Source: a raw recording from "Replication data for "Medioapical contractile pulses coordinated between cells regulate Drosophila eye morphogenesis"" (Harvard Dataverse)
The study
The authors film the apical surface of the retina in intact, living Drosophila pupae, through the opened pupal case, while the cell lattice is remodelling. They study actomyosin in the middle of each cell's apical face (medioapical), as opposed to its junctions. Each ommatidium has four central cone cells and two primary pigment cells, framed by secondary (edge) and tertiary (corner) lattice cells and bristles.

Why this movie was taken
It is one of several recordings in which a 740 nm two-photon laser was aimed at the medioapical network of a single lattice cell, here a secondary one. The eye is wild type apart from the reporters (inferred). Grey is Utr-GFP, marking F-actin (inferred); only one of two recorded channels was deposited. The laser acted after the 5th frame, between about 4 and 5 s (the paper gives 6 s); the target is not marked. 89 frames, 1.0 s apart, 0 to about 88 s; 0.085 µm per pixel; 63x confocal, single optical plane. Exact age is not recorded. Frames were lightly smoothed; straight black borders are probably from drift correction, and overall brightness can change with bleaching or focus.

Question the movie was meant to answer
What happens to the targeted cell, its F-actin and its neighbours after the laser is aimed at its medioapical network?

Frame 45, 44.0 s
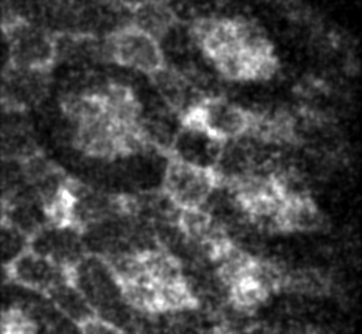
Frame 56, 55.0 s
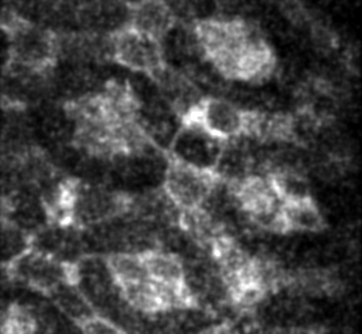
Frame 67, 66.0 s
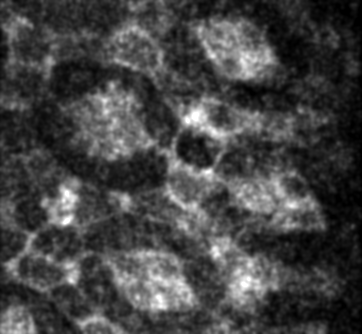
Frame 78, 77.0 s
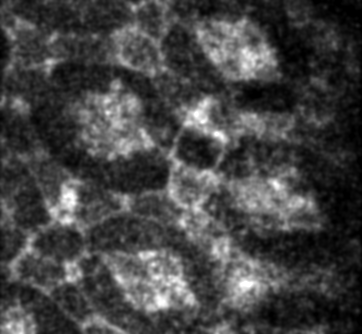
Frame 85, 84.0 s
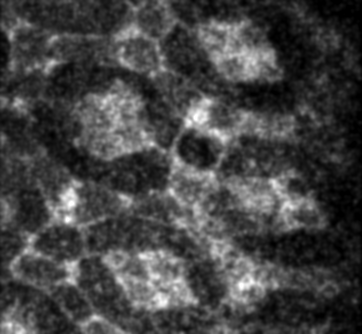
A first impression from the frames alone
The neighbour below shrinks after a delay of about 40 s, opposite to the target. Seen: this cell keeps its size until about 45 s, tapers by 48-55 s, and is about a quarter smaller by 77-84 s, while the target grows across the shared junction. Inference: the delay suggests more than instantaneous passive yielding. The neighbour could start its own contraction pulse, respond to altered junctional force, or be squeezed once the target has expanded enough. Coupled opposite area changes would mean medial networks in adjacent lattice cells normally balance each other. An ordinary pulse is not excluded.

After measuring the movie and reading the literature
One neighbour shrinks 40 seconds after laser cut
After a laser wiped the actin meshwork from one lattice cell of a fly eye, that cell grew steadily, while the one neighbour that could be traced held its size for about 40 seconds and then shrank by roughly an eighth to a quarter, for reasons this movie cannot settle.

The cause could not be tested: there is no sham cut, no myosin channel for this movie, no z-stack, only five seconds before the cut, and one traceable lattice-cell neighbour (1 of 1). What follows is a description of that cell.

The target loses its medial F-actin at once (100 to 32 units) and its apex grows by about 27%. The cell below keeps its area until about 45 s (1.02 of the start) and then shrinks, to 0.86-0.88 by boundary tracking over 18 runs or by 27-29% by watershed. 'About a quarter' is thus the upper half of a method-dependent range; late thickening of the left and upper cortex makes the edge ambiguous. The delay is firmer: breakpoints at frames 38-51, mostly 46-51.

Could the recording have made it? Smoothing and five-frame averaging cannot create a 40-second delay. The focal jump at frames 85/86 is excluded, and no earlier drift along it was found. Tilt or doming in a single plane remains possible.

Is it more than ordinary fluctuation? Of six uncut lattice cells traced here and in four sister movies, none fell by more than 6.3% in 36 s, against 14.4% for the neighbour. That speaks against a routine event. Yet two of the six rose by about 16% in the same span, so swings of this size exist, six is few, and tracing error is 3-14%. An earlier tracing of one uncut cell gave 8-10%.

Simple displacement is also awkward. The target gained about 1.5 um2 by frame 45 at no cost to the neighbour, and the two grew together (correlation +0.79). The later -0.93 is two trends; it is -0.32 detrended and -0.06 for short differences. The shared junction moves in by up to 0.6 um, but the left edge, not shared with the target, moves too. Medial F-actin becomes denser while its integral stays flat, which fits squeezing as well as contraction.

I put an independent pulse plus a yielding junction at 0.35, passive squeeze 0.30, cut-triggered contraction 0.20, imaging effect 0.15: no clear winner.

Repetition at a target's border was not testable in any of five sister movies. The source paper could not be opened; its title already states coordination between cells. The nearest opened paper reports neighbours competing for area in the ventral furrow. Only the delay, in one cell, might be extra.

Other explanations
1. Passive squeeze by, or pull from, the expanding target (about 0.30). For: shared junction moves into the neighbour; flat integrated F-actin suits concentration of an unchanged meshwork; the fall exceeds 6 of 6 uncut cells. Against: target gained ~1.5 um2 by fr 45 with no neighbour loss; left edge moves too; target growth does not change at 45 s. A threshold is not excluded.
2. Cut-triggered active contraction of the neighbour (about 0.20). For: delay; fall larger than 6 of 6 uncut cells. Against: no myosin or Rho1 readout, no sham, no repeat, no rise in total F-actin.
3. Imaging or segmentation effect: tilt, apical doming or cortical thickening shifting the apparent edge (about 0.15 for most of the change). For: borders broaden after fr 60; methods give 12% versus 27-29%; single plane. Against: two methods agree in sign and timing; no drift toward the fr 86-89 plane before 85. Drift in another direction is not excluded.

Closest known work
Nearest opened: PMC4445457 (passages), Drosophila ventral furrow: neighbouring cells compete for area reduction by force balance and pulses can stall each other's constriction. Same idea of opposed neighbours; differs in tissue and no ablation delay in the passages read. PMC3997421 (opened, passages): amnioserosa; first- and second-neighbour vertex recoil after cutting, not a delayed area change. Nearest by title but not openable: PMC10737437, same tissue and experiment (title from record). Seen only as search openings: PMC4683098 (optogenetic local inhibition of contractility), PMC4775222 (contractions of surrounding cells and junction growth). Left as possibly new: only the ~40 s delay in one neighbour.

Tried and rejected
First focus proxy suggested gradual drift from frame ~30 (0.47 by fr 85); rejected, since projection on the fr 82-85 to 86-89 jump gave none: it was temporal decorrelation. Frames 86-89 left out of area claims. First control seeds misplaced, redone; BLup there still failed and was discarded. 'Opposite throughout' rejected: both cells grow before ~30 s. F-actin recruitment not supported: integral flat. My earlier draft used the 8-10% fall of one uncut cell to argue that such changes are ordinary; the wider test gives 5% for that cell and no comparable fall in 6, so that argument is weakened.

